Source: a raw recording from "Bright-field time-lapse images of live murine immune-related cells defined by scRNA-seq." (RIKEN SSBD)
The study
Single live mouse cells were filmed in bright field, then isolated by an automated cell picker and profiled by single-cell RNA sequencing, which gave each cell its type. One set covers three cell lines (T cell, leukemia, hematopoietic progenitor), apparently imaged as a mixture (inferred from the file name); another covers primary blood CD4+ T, CD8+ T and B cells.

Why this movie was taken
It is one recording of many in a collection pairing label-free movies with sequencing-based cell types; it was not chosen for a particular event. The central cell was assigned to the T cell line; any other cell in view is of unknown type. No treatment, stimulus or control is recorded; medium, temperature and substrate are unknown. Greyscale transmitted light, Nikon Ti2-E, 20x objective, one focal plane, no reporter: brightness is optical contrast and depends on focus. 30 frames, 1 min apart, 0 to 29 min. Field 32 x 32 µm, enlarged 4x (bicubic) to 0.08 µm per pixel from 0.32, so the enlargement adds no real detail; fixed contrast, no frames dropped or averaged. The crop appears re-centred on the cell in each frame (inferred), so travel cannot be read, and neighbours or debris may shift with the crop.

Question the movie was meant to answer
What do the outline, size and internal bright-field texture of this cell look like, and do they change over 29 min?

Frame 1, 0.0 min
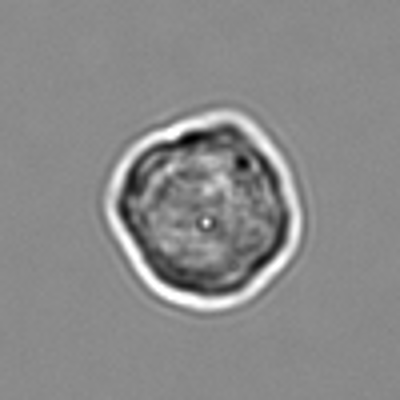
The system is a single mouse T-line cell, a lymphocyte identified afterwards by its RNA. In such cells a large nucleus usually fills most of the volume, leaving a thin shell of cytoplasm with mitochondria, vesicles and lipid droplets. Under the plasma membrane, an actomyosin cortex sets the outline: contractile tension rounds the cell, while local actin assembly or weak membrane attachment pushes out ruffles and blebs. The movie asks how steady this outline, size and internal texture stay over half an hour without a recorded stimulus, so any change should reflect the cell's own activity or its culture conditions.

The cell now appears intact and unpolarised. It measures roughly 13 to 15 µm across, large for a resting T cell but normal for a cycling line, and it has neither a leading edge nor a trailing uropod. Its cortex is not evenly rounded: blunt corners and shallow indentations suggest uneven tension or low protrusions, though one frame cannot show whether they move. The continuous, sharp refractile border argues against lysis. The mottled interior shows no clear nuclear boundary, chromosome plate or furrow, so cell-cycle stage stays open. Two compact granules stand out, one central and one near the cortex, probably lipid droplets or dense vesicles; their opposite contrast may simply mean different depths.

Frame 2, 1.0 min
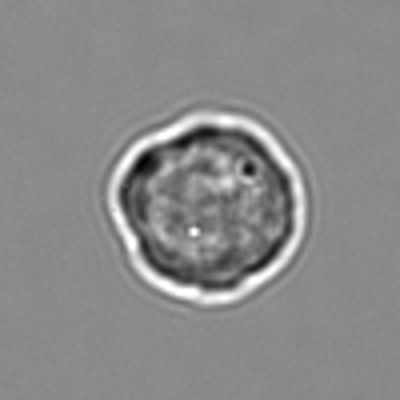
The cell's cortex is remodelling within a minute, while the cell also turns slightly. The peripheral granule and the mottling both shift clockwise around its centre by roughly 8 to 9°, so part of the apparent movement of corners is rotation. Turning alone cannot explain the rest: the blunt corner nearest the peripheral granule has flattened, and new notches about 0.1 µm deep have appeared on the opposite side, leaving a more scalloped outline. Overall diameter has barely changed, so the cell is redistributing its surface rather than visibly swelling or shrinking. Local actin assembly and myosin contraction probably drive this, with small ruffles or low blebs both possible. No side has become a sustained front.

The interior is also mobile. The two granules, if they are the same ones, have moved about 1 µm farther apart, which neither re-centring of the crop nor in-plane turning can explain. Motor transport, cytoplasm displaced by the shifting cortex, or tilting of the whole cell could each do this. A dense patch now lies under the cortex in one shoulder, perhaps a membrane fold or gathered cytoplasm, though a focus change is possible.

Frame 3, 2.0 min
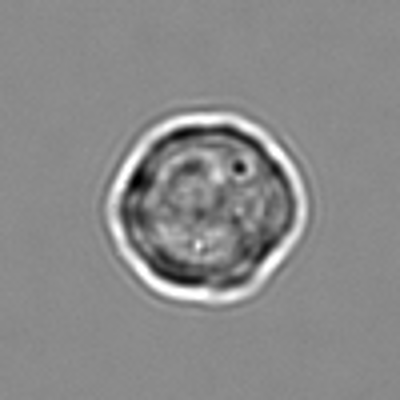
The cell, or at least its cortex and contents together, is probably turning as a unit, now back the other way from the slight turn at 1.0 min. The peripheral granule, the inner granule and the dense subcortical patch have all shifted around the cell in the same direction by roughly 10 to 15°, and several shallow dents appear to have moved with them. Separate motor-driven transport would be unlikely to coordinate all three, so weakly attached rolling or rotation fits better.

Rotation is not the whole story. The dents beside the dense patch and on the flank below it have largely smoothed out, suggesting that the cortex is also relaxing locally or retracting low protrusions. The inner granule is fainter and farther from the centre, as tilting or its own movement would produce. Curved internal contours are now clearer, possibly nuclear structure at a new depth. Overall size is unchanged, and the cell remains unpolarised.

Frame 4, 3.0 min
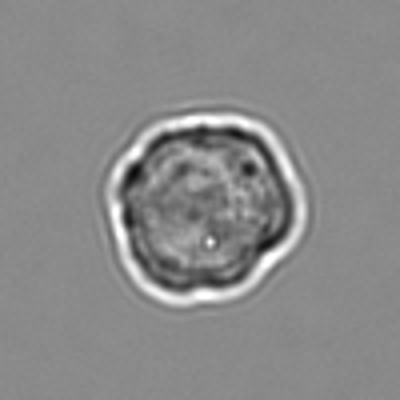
The cortex is actively remodelling again, and the simple turning described at 2.0 min does not continue. The two granules move about 0.9 µm in the same direction, keeping nearly the same spacing, while the dense subcortical patch shifts slightly the opposite way. In-plane rotation would carry the granules on opposite sides of the cell in opposite directions, so bulk cytoplasmic flow or an out-of-plane tilt now fits better. The peripheral granule blurs as the inner one sharpens, consistent with a tilt, but a small focus change could also do this.

The outline has become more lobed at constant diameter. Notches have formed or deepened beside the dense patch, along the flank below it and at the pole near the inner granule, while the cortex near the peripheral granule has bulged out. Flanks that relaxed a minute ago are thus indented again, so cortical tension is probably fluctuating locally, with low ruffles or blebs between the notches. No lobe dominates, and the cell remains unpolarised.

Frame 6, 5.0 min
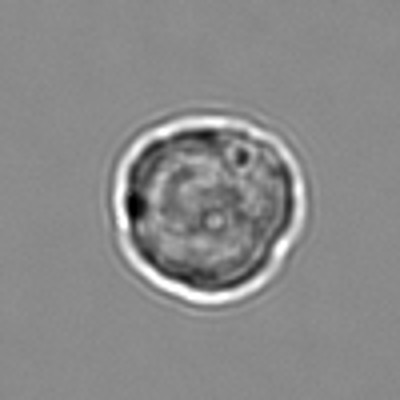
The cell has resumed turning, now with a tilt, while its cortex relaxes toward a rounder shape. The subcortical patch and both granules travel around the cell centre in the same direction by roughly 15 to 20° over two minutes, which favours rolling of a weakly attached cell over the bulk flow considered at 3.0 min. In-plane rotation alone is not enough, because the inner granule also moves about 1.7 µm closer to the centre and broadens as it leaves focus. Tilt would do both, although independent transport of that granule is possible.

Most of the notches seen at 3.0 min have smoothed out. Another opened sharply beside the peripheral granule at 4.0 min and had nearly flattened by 5.0 min, while the flank away from the patch straightened and then dented again. These minute-scale reversals exceed what turning can explain and probably reflect local actomyosin contraction and release. The cell remains unpolarised, with no clear change in size.

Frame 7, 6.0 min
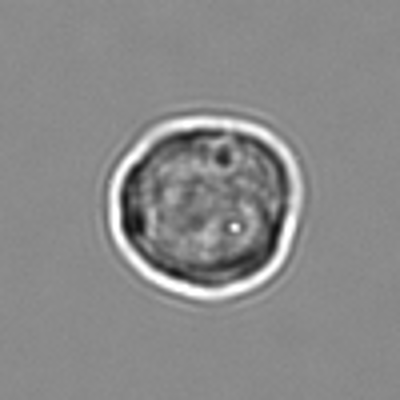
The cell is still turning: the peripheral granule and the dense subcortical patch have moved around its centre in the same direction by about 13 to 16° in one minute. The inner granule goes the same way but roughly twice as far in angle, moving about 2 µm outward and becoming a sharp point as it returns to focus. This undoes much of the inward shift reported at 5.0 min, so that shift need not have been steady rolling; a rocking tilt, or the granule's own movement through the cytoplasm, now fits better.

The patch has lost contrast and stretched along the cortex, as a membrane fold would if it tilted or began to flatten. The sharp notch on the opposite flank has opened into a broad, flat side, while a shallow dent has formed above the patch. Cortical tension is therefore probably still shifting from place to place. A curved band has become distinct just inside the lower cortex, possibly an overlapping membrane fold or the edge of the nucleus. Size is steady and no front has formed.

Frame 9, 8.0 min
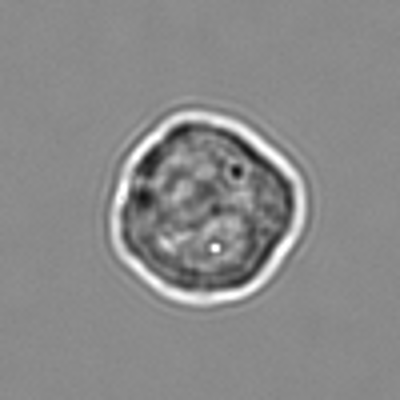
The cell pauses, then turns back the other way while its cortex becomes more angular. Both granules and the dense subcortical patch barely move until 7.0 min. In the next minute the peripheral granule, the patch and the internal mottling travel around the cell centre by about 22 to 28°, and the inner granule by roughly 40°, all opposite to the turn seen from 4.0 to 6.0 min. This one minute undoes much of that turn, so the cell is rocking back and forth rather than rolling steadily. A weakly attached cell pulled by changing contacts could do this, and shifting fluid drift could too. The inner granule has outrun the other markers, supporting some tilt or movement of its own through the cytoplasm.

Turning a nearly round cell cannot create the new outline: the flank beside the peripheral granule has flattened, a blunt corner projects beyond it, and the flank over the patch has straightened. Uneven actomyosin tension probably does this. A second dense patch now lies near the first, perhaps another membrane fold or a split one. The cell's overall size is unchanged, and the corner is too brief to call a front.

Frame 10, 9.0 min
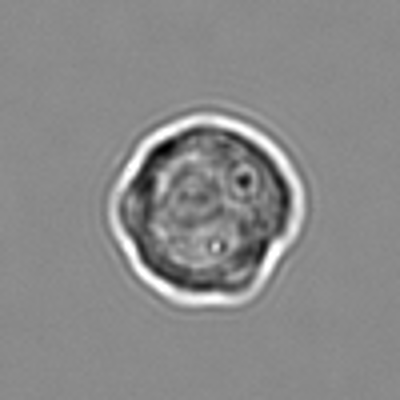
The cell keeps turning in the direction it took at 8.0 min while its cortex indents more strongly. The peripheral granule, both dense patches and the internal mottling move around the cell centre together by roughly 13 to 16°, so most of the cell turns as one body. The inner granule, which had been outrunning them, hardly moves. It alone breaks step, which points to its own transport or local flow around it, though it may simply lie at another depth in a tilting cell. Both granules have changed contrast, which fits tilt, though a small focus shift could do the same.

The flank beside the peripheral granule has rounded out, and the cortex across from the patches has sharpened into a notch about 0.3 µm deep with a small lobe beside it. On the opposite flank, a low bulge holds a pale pocket bounded inside by a dark band. Local actomyosin contraction probably draws in the notch; the bulge could be a shallow bleb or a folded ruffle. Concentric internal contours may outline part of the nucleus or be defocus rings. Overall size is steady, with no dominant front.

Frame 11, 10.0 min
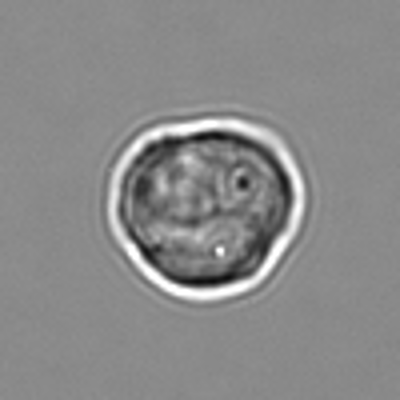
The cell has nearly stopped turning, so its cortex can be seen relaxing and reshaping without a rotation to confuse the reading. Both granules shift by less than about 0.5 µm and keep nearly the same spacing, yet the notch opposite the dense patches opens into a shallow dent and its neighbouring lobe merges into the outline. The low bulge with the pale pocket also blends into a smooth flank, so it was short-lived, as a retracting bleb or an unfolding ruffle would be.

The flank over the patches moves outward as both patches fade, probably because folded membrane there is flattening, though a slight tilt or focus change could also lower their contrast. A new shallow dent beside this flank and a slightly oval outline suggest that cortical tension has shifted rather than simply dropped.

The concentric internal contours have broken into mottling, which weakens their reading as a nuclear edge. The cell remains intact and unpolarised.

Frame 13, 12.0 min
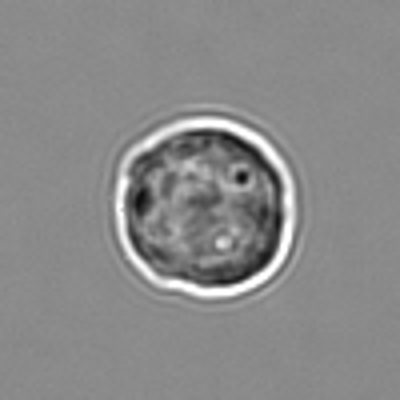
The cell draws in and rounds up while its turning stays halted. Its wider axis shortens from about 15.7 to 14.5 µm while the other hardly changes, and its projected area falls by about 6%, mostly in the second minute. Cortical tension probably pulls in the broad flanks. Tilting of a slightly oval cell would look similar, and without cell height this cannot be read as volume loss.

The line joining the two granules swings by about 10° and then back, so they rock rather than continuing to turn. The mottling between them changes almost completely by 11.0 min although the granules hardly leave their places, consistent with a shift in depth or internal stirring. The pale granule ends broader and fainter while the dark one stays sharp, consistent with a small tilt or independent movement in depth.

The cortex remains locally active: the dents seen at 10.0 min mostly smooth out within a minute, while one beyond the pale granule deepens into a small notch. A dense patch fades further, then returns strongly within about 1 µm of its old place, which weakens my earlier reading of lasting fold flattening; refolding or a tilt in and out of focus fits better.

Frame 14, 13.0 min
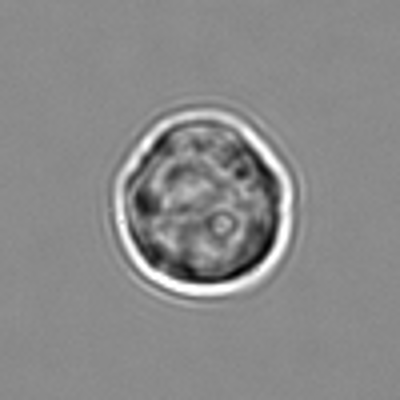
The cell reverses its brief rounding: one broad pole pushes out while both flanks beside it flatten, giving a blunt dome with a shoulder on each side. That axis lengthens by about 0.5 µm and the width barely changes. The cortex is probably tightening along the two flanks and yielding between them, as in a broad, low bulge, although tilting of an unevenly shaped cell could give a similar outline. The rounding seen at 12.0 min was therefore a passing fluctuation. On the far side, the notch that had just deepened has smoothed out, and dense material now lies beneath it, possibly folded membrane.

The granules draw about 1 µm closer, mainly because the pale one moves toward the centre while the dense subcortical patch nearly stays put. Rigid in-plane turning cannot do this; tilt or the granule's own transport could. The pale granule now appears as a ring, which fits a change in depth better than a newly formed vesicle. One frame is too little to call the dome a front.

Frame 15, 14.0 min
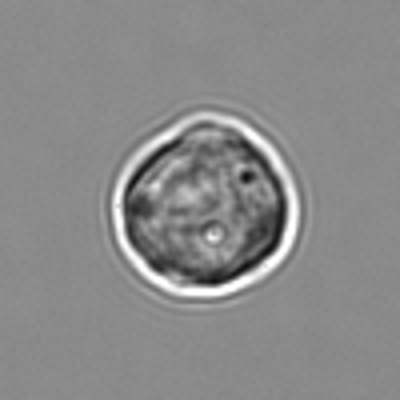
The broad dome does not develop into a front. Within a minute it narrows to a low cap, while the flanks below it spread outward. The cell widens by about 0.7 µm with its long axis almost unchanged, so the cortex that had tightened beside the dome has probably relaxed there. A shallow concavity now sets off the cap on the side nearer the dense patch, as local contraction at its base or a shrinking low bulge would produce. Toward the opposite pole, rounded cortex flattens into facets meeting at a blunt corner, so tension still appears uneven. Tilting of an irregular cell could contribute, and the wider outline need not mean swelling.

The granules move about 0.9 µm apart, largely reversing their approach at 13.0 min. The pale granule makes most of this move, swinging back around the cell, while the dark granule and the patch stay within about 5° of their places, so in-plane turning does not explain it. The pale granule's ring has regained a bright centre and the dark granule has sharpened, supporting a reversible change in depth or focus.

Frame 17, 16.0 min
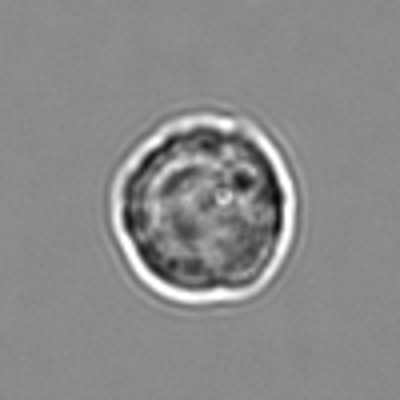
The cell's pale granule crosses the interior largely on its own. It moves toward the dark granule, slowly at first (about 1 µm) and then by about 2 µm in the second minute, cutting their spacing from about 5.4 to 2.1 µm. The dark granule and the dense patch shift far less, and most recognisable mottling away from its path keeps its place to within about half a micrometre. A roll of the whole cell large enough to sweep the granule this far should have replaced much of that texture, so transport of the granule or local cytoplasmic flow fits better. Some tilt remains possible, because new dark spots appear near the far pole.

The cortex keeps reshaping as the projected area recovers by about 4%. The cap broadens into a sharp corner above a concave flank at 15.0 min; by 16.0 min that flank has filled out, the cap's margin is finely scalloped and a shallow notch indents the opposite pole. Local contraction and folding probably cause this.

A curved band just inside one flank persists and sharpens, partly reviving the nuclear-edge reading, although a fold or defocus remains possible.

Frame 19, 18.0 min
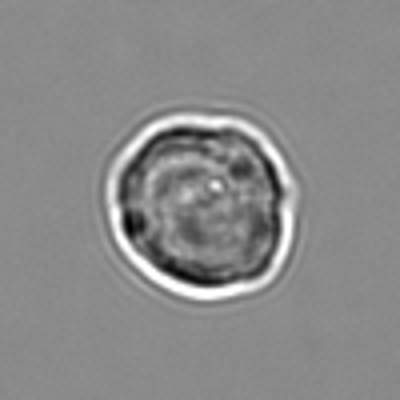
The pale granule's crossing has largely stopped, while the cell's cortex keeps changing shape. The two granules stay about 2 to 2.4 µm apart instead of continuing to converge, and both drift less than 1 µm toward the former cap, mostly in the second minute. The pale granule fades to a weak ring, then returns as a compact point while the dark one softens, so slight tilt or independent movement in depth probably continues.

The scalloped cap and the notch at the opposite pole smooth out by 17.0 min. A blunt shoulder bulges beside that pole and partly rounds off, then a small corner appears on the flank above it, with a dent below. Local contraction and brief ruffling or blebbing would explain this at nearly constant size. On the opposite flank, a faint subcortical patch darkens sharply and stays dark, possibly folded membrane or gathered cytoplasm.

The curved inner band persists through these changes, strengthening the nuclear-edge reading, although its alignment with the cortex keeps defocus fringes possible.

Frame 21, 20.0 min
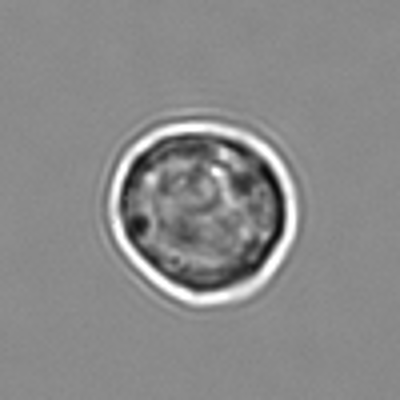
The cell rounds up again, with its cortex smoothing in steps at nearly constant size. The small corner and the dent below it are gone by 19.0 min. The shallow dent at the pole nearest the granules persists for that minute, then fills out into a smooth arc by 20.0 min. The opposite pole moves the other way, its cortex straightening into two facets that meet at a blunt corner. Tension has therefore probably evened out over most of the surface but not all of it.

The pale granule swings past the dark one at nearly steady spacing: the line joining them turns by about 60°, while the subcortical patch hardly moves around the cell. Whole-cell in-plane turning cannot do this; local cytoplasmic flow, independent transport or tilt could.

That patch is now a compact, round body set slightly inside the cortex, so a vesicle or granule fits better than the membrane fold I suggested at 18.0 min. The curved inner band has broken up, again weakening the nuclear-edge reading.

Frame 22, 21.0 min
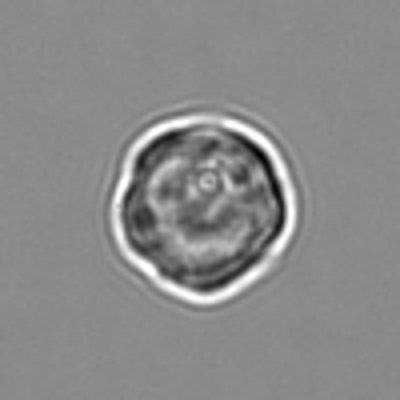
The cell's brief rounding ends as its cortex indents again at several places within a minute. Shallow dents appear on the flank above the subcortical body and on both sides of the blunt pole, which now projects as a tapered dome, while the opposite pole bulges slightly. Overall diameter stays near 14.5 µm, so this is surface redistribution, probably by local actomyosin contraction with cortex yielding between the dents. With dents spread around the cell, no front is forming.

The interior is probably tilting or shifting in depth. The pale granule moves about 1 µm inward and appears to become a ring, as at 13.0 min, while the subcortical body softens and broadens almost in place. A small focus change could blur both, but not by itself move the granule.

A pale arc now surrounds much of the central cell, about 7 to 8 µm across. It could be the nuclear margin at a new depth, although the earlier curved bands did not last.

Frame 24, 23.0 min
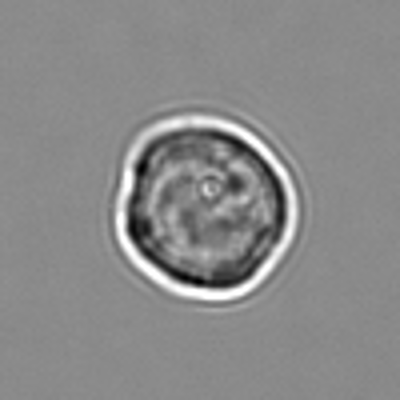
The cell's cortex partly evens out again at nearly constant size. By 22.0 min the tapered pole has broadened into a low, rounded end, and over the two minutes the dents on either side of it mostly fill, as local relaxation would produce. The dent above the subcortical body lasts throughout, and the flank nearest the dark granule straightens by 23.0 min. Tension therefore probably shifts around the cell rather than simply dropping.

The pale granule swings about 1.5 µm away from the dark one, swelling to a filled bright spot, then returns most of the way as a small ring, leaving them about 2 µm apart. Its reversal, with little matching movement of the body, suggests a brief rocking tilt or back-and-forth transport rather than sustained flow. The body fades, then darkens against the cortex, so the fold reading I downgraded at 20.0 min stays open.

The pale central arc persists along one side, modestly favouring the nuclear margin, although defocus remains possible.

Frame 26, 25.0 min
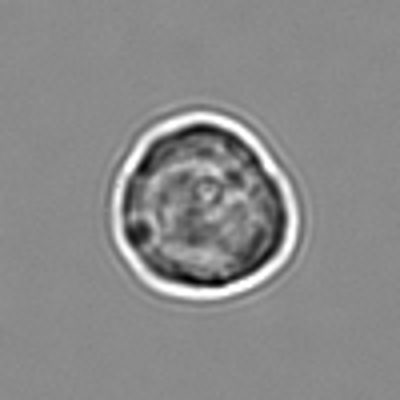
The cell's cortex shifts its indentations from one flank to others, leaving a pear-like outline at nearly constant size. By 24.0 min the dent above the subcortical body fills and the opposite pole sharpens into a blunt corner, while a new dent opens beside the dark granule. That dent persists at 25.0 min, joined by a shallower one across the cell; between them the cortex projects as a dome, and the opposite pole broadens. Local contraction with yielding between the dents probably explains this, although tilt could contribute.

The line joining the granules and the body swing slightly one way, then back farther by about 20° and 10°, respectively. Their shared direction suggests whole-cell rocking, with tilt or internal movement adding the difference. The body becomes round and set off from the cortex, again favouring a vesicle or granule over a fold.

The pale central arc persists while the dome extends beyond it, strengthening the nuclear-margin reading without settling it.

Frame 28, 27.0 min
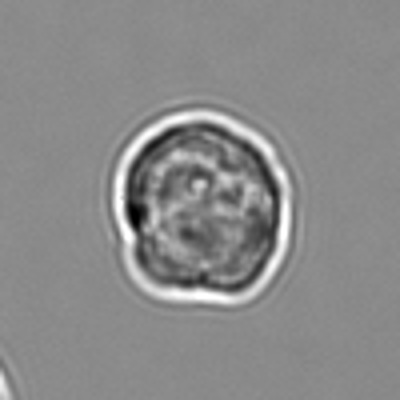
The cell's cortex draws in more sharply at one end, which probably reflects local actomyosin contraction with the surface between the contracted sites pushed out. By 26.0 min the broad end below the subcortical body tapers to a blunt corner and the dent beside the dark granule has filled. A minute later the remaining dome dent smooths out, while a notch opens beside the body and another dent indents the end, leaving a rounded lobe between them. The lobe already contains mottled cytoplasm, so it is not an obvious clear, fresh bleb. The cell narrows by roughly 0.8 µm and lengthens by about 0.5 µm, without evident net shrinkage.

The line joining the granules turns by about 30° while the body stays put, then both turn about 15° the same way. Internal flow or tilt followed by whole-cell rocking fits this sequence. The body now lies darkly against the cortex beside the notch, reviving the fold reading, though a pressed vesicle remains possible. The pale arc persists in patches.

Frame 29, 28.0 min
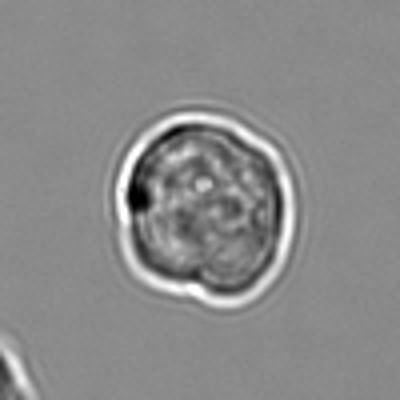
The cell keeps turning as a unit, in the direction it took at 27.0 min, while its cortical contraction concentrates at one site. The subcortical body and the dark granule move around the cell centre in the same direction by roughly 13 to 22°, and the internal mottling and the end dent follow by a smaller angle. The pale granule hardly moves, so tilt, internal flow or its own transport must add to the turning.

The end dent deepens into a notch nearly 0.4 µm deep and the cortex beside it bulges as a rounded lobe, as local actomyosin contraction would produce. Its one-sided position gives no support for a division furrow. The notch next to the body largely fills, while the upper flank opposite it becomes concave. Overall size is steady.

The body becomes rounder and darker as that neighbouring notch relaxes, which weakens the fold reading I revived at 27.0 min and favours a dense granule or vesicle pressed against the cortex. A neighbouring cell is nearer by about 2 µm but still about 12 µm away, so contact with it did not cause the notch; which cell moved cannot be read.

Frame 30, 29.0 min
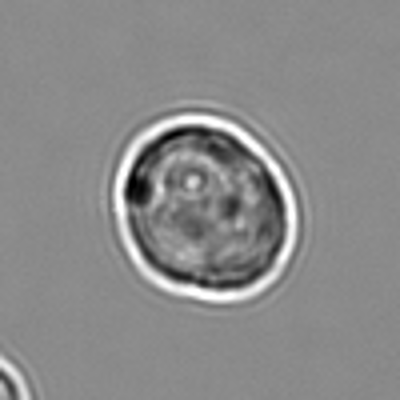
The cell releases its strongest indentation within a minute, so the cortex probably relaxes where it had just contracted. The end notch opens to a trace and its lobe flattens into a broad, smooth arc. The cell does not round up: it stays about 16 by 14 µm, but its long axis now runs about 24° from its former line, opposite to the slight turn of the body, so the cortex has changed shape rather than merely rotated. Projected area falls by only about 2%. This reversal further weakens the furrow reading. The concave upper flank straightens.

The turn slows: the subcortical body advances only about 5 to 10° and the dark granule hardly moves, while the pale granule shifts nearly 1 µm. Local flow, transport or tilt could explain this. The body now looks double, so a granule beside a fold is possible. The pale arc becomes more continuous but curves around the pale granule, favouring a defocus ring and weakening the nuclear-margin reading.

Over 29 min, the cell stays intact while its outline and texture fluctuate. Its projected area dips by about 11%, from 188 µm² at 0 min to 167 µm² at 13 min, then partly recovers to about 175 µm²; no lasting front or division appears.

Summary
A T-line cell sets its outline through an actomyosin cortex around a large nucleus and mobile cytoplasm; this cell kept its cortex restless without polarising. At 0 min it was blunt-cornered. It rocked rather than rolled: its markers turned one way at 1–2 and 3–6 min, turned back by about 35 to 40° at 7–9 min, paused, rocked by about 10° at 23–25 min and turned again at 26–28 min. Dents, notches and low lobes, only about 0.1 to 0.4 µm deep, came and went, usually within one to three minutes. The cell drew in and rounded at 12 min, made a broad dome at 13 min that shrank within a minute, rounded again at 20 min, and indented at several sites by 21 min. Its strongest late notch, at 28 min, had nearly gone by 29 min.

Local contraction and relaxation probably drove these changes, although tilt contributed. The pale granule crossed toward the dark one at 14–16 min and swung past it at 18–20 min while much of the surrounding texture stayed in place, so transport or local flow acted besides turning. The cell stayed intact, with no lasting front or division.

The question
The movie answers partly. The cell's outline is clear: nearly round but angular or lobed, bounded by a continuous refractile edge, and changing by the minute (compare 0, 6, 13, 21 and 29 min). Its projected span, rim included, stays about 14–16.5 µm, widest at 3 min. Its projected area is not quite constant: about 188 µm² at 0 min, 167 at 13 min, 181 at 26–27 min and 175 at 29 min. Without height this says nothing firm about volume. Other T-line cells in the collection differ: one stays smooth and round, within about 3% of its mean area, one is as lobed as this cell, and one is polarised with a tail. The restlessness is therefore real, but not a constant feature of the line.

The interior is mottled, with pale and dark granules and dense subcortical material. This texture changes (13, 21, 29 min), most completely at 10–11 min, but one focal plane cannot separate reorganisation from tilt or defocus. The nuclear boundary remains unresolved.

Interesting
1. The cell turned in episodes and reversed. This could mean weak, changing adhesion or shifting fluid drift. The reversal at 7–9 min is secure, because granules, patch and mottling moved together, and it explains why the dark granule lies at a similar angle at 0 and 13 min. Faster imaging with surface-bound beads, on adhesive and non-adhesive substrates, would test the cause.

2. The cortex indented repeatedly without choosing a front, perhaps reflecting fluctuating tension below the threshold for polarity. I am confident of the shape changes, but only moderately of their cause. Blebs grow within tens of seconds in other cells [PMC9337749], so one frame a minute can miss them. Faster actin and myosin imaging with myosin inhibition would separate contraction from ruffling and tilt; lowering Arp2/3 is a less clean test, because it reduces cortical tension and triggers blebbing in T cells [PMC7028084].

3. Dense material lay under the same flank at 6, 13, 21 and 29 min while the granules rearranged, and it turned with the cell at 7–9 and 26–28 min. It could be a persistent organelle cluster, or folds re-forming at one site of the cortex. It faded at 11 min, so its continuity is uncertain. Membrane, lysosome and lipid-droplet dyes with z-stacks would identify it.

